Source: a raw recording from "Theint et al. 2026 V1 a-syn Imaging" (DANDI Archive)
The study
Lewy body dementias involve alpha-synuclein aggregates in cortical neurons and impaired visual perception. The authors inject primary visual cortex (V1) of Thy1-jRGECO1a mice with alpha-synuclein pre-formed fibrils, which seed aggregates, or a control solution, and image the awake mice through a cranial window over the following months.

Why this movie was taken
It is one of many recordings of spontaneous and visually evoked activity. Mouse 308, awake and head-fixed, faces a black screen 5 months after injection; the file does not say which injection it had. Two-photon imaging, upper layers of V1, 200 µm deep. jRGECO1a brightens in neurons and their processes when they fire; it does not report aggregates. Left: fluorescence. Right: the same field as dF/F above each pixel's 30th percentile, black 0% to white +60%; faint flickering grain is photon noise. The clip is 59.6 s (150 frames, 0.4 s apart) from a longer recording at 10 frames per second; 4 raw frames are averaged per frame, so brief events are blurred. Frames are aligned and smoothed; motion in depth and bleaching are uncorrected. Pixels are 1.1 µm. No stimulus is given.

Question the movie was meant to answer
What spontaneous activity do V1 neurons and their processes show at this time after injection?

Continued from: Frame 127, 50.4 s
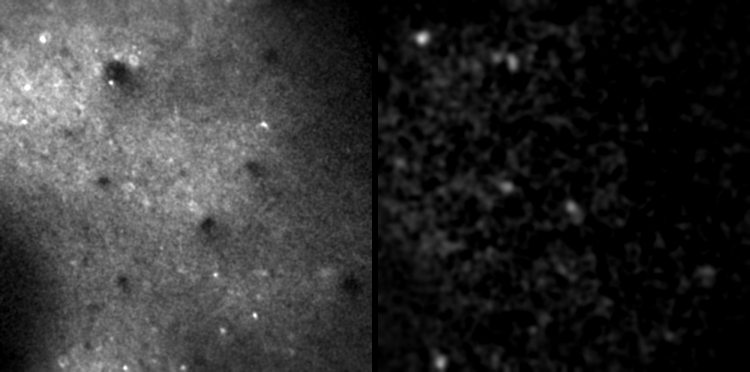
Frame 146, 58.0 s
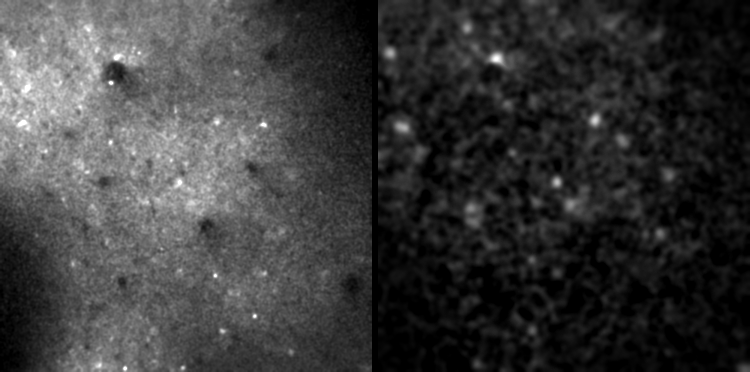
V1 falls to the lowest activity of the clip and then, by 58.0 s, scattered neurons and neuropil brighten together. The far upper-left site and most other sites raised at 50.4 s are lost by 51.6 s. At 53.2-53.6 s fluorescence is 7-9% below its usual level across the field, and at 57.2 s it dips 7% again, with hardly a cell active. The steady specks keep their brightness, so this is not a dimmer beam; most probably the neuropil is nearly silent.

Two neighbouring sites on the upper vessel's rim are active through this stretch. The right one is strongest at 54.0-54.4 s; the left one takes over at 55.6 s, is strongest at 56.0 s, falls silent at 57.2-57.6 s and is bright again at 58.0 s. Alternating bursts in two cells fit this, though a small tilt in focus could mimic it.

At 58.0 s cells above and above-left of the central vessel brighten in fluorescence as well as dF/F, along with far-left sites, making about ten in all. The specks hold steady, so shared input is plausible, but the diffuse rise, strongest in the upper field, could still include motion. Most neurons stay dim.

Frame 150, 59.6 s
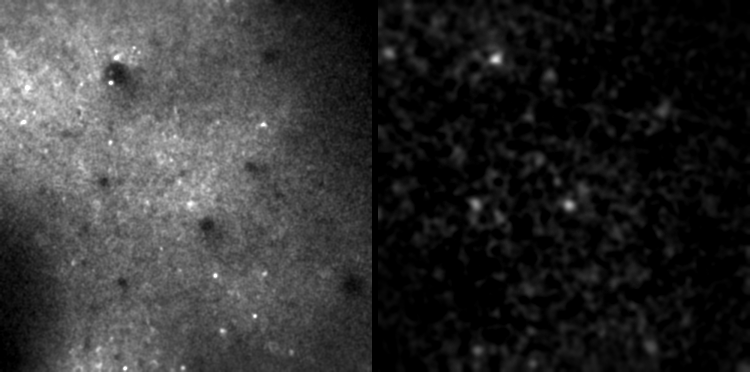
The scattered activation at 58.0 s winds down over about a second, as neurons fire less and less rather than stopping at once. Two neurons above the central vessel dim only slowly through 58.8 s and are lost by 59.2 s, while diffuse dF/F also falls progressively. In V1 of other Thy1-jRGECO1a mice the indicator halves in 110-180 ms [PMC6181368], so signals lasting 0.8 s need further spikes, followed by clearance. The bright speck below the large upper vessel stays visible, so spiking in those two cells is well supported, though depth motion may add to the diffuse loss.

Other neurons follow their own course. The far upper-left cell brightens after 58.0 s, holds through 58.8 s and then drops. The upper vessel-rim cell dips at 58.8 s and recovers at 59.2 s, suggesting renewed spiking. By 59.6 s a cell next to the central vessel and a site just below the small left-hand vessel are raised again, near where both were active at 58.0 s, possibly from new bursts.

The clip thus ends in sparse, rotating activity, which alone cannot reveal which injection this mouse had.

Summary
Pyramidal neurons in upper V1 fire when recurrent and arousal-linked inputs outweigh local inhibition. Calcium entering with each spike brightens jRGECO1a, and its clearance dims it; in other Thy1-jRGECO1a mice the signal halves in 110-180 ms [PMC6181368], so flares here can vanish within one frame and longer ones need repeated spikes. About five cell-sized sites are active in an average frame while most cells stay dim. On this background, diffuse signal and scattered cells rise together for about a second or less near 0.8, 9.6, 13.2, 15.6, 21.2, 35.2, 42.8, 49.6 and 58.0 s, with roughly 8-14 sites active. The tissue also shifts in depth at 15.6, 21.2, 42.8 and 49.2 s, and drifts near 32 s. The shifts last, whereas the rises do not, and the layers are almost equally bright, so motion alone explains the rises poorly. Between them single cells take turns: one left of the central vessel from 23.2 to 26.4 s, one on the upper vessel's rim from 38.4 to 42.4 s. Activity is lowest at 53.2-53.6 and 57.2 s.

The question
The movie answers this partly. It supports sparse, asynchronous spontaneous firing, punctuated by brief, partial co-activation of cells and neuropil, with most neurons still not recruited. The cell-body evidence is best at 1.6-2.8, 4.4-5.2, 9.6-11.2, 13.2, 23.6-26.0, 35.2, 38.8-42.0 and 58.0-59.2 s. Sites that first appear with a shift, such as the lower-field profile and the cell above the upper vessel at 44.0-48.0 s, are less certain. Processes are too: the branching signal at 13.6 s and beaded line at 21.2 s fit dendrites or axons, but neither can be traced to a cell, and thin structures are the ones most easily changed by depth motion [PMC7318612]. Spike rates are unresolved, and one minute from one animal of unknown treatment, without a labelled comparison, cannot show any effect of fibrils.

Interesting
1. A site on the large upper vessel's rim is bright at 13.2-14.4, 38.4-42.4, 55.6-56.8 and 58.0-59.6 s, and trades places with neighbours at 14.0 and 54.4 s. It could be a persistently excitable neuron or two alternating cells. I am moderately confident of repeated spiking, less of alternation, since focus changes there. Fast volumetric imaging with a calcium-independent marker would test this.

2. The largest field-wide rises tend to coincide with small shifts of the brain, while those at 0.8, 9.6, 13.2 and 35.2 s come without a lasting one. Body movement may cause both the shift and a burst of cortical input, and one neuron right of centre flares in two such events, at 15.6 and 49.6 s. My confidence is low: in darkness, excitatory V1 neurons were largely unresponsive to locomotion [PMC5030095], and motion within a frame could add signal. Unaveraged frames, a reference channel, and pupil and running records would separate these.

3. Several bright specks persist from 0.0 to 59.6 s, keeping their brightness while the field around them varies by about 10% either way. Indicator stored in lysosomes is likely, as known in these mice [PMC6181368]; lipofuscin is possible. I am fairly sure they are not reporting firing. Spectral imaging, then staining the same tissue for lysosomes and phosphorylated alpha-synuclein, would test this and any link to aggregates.

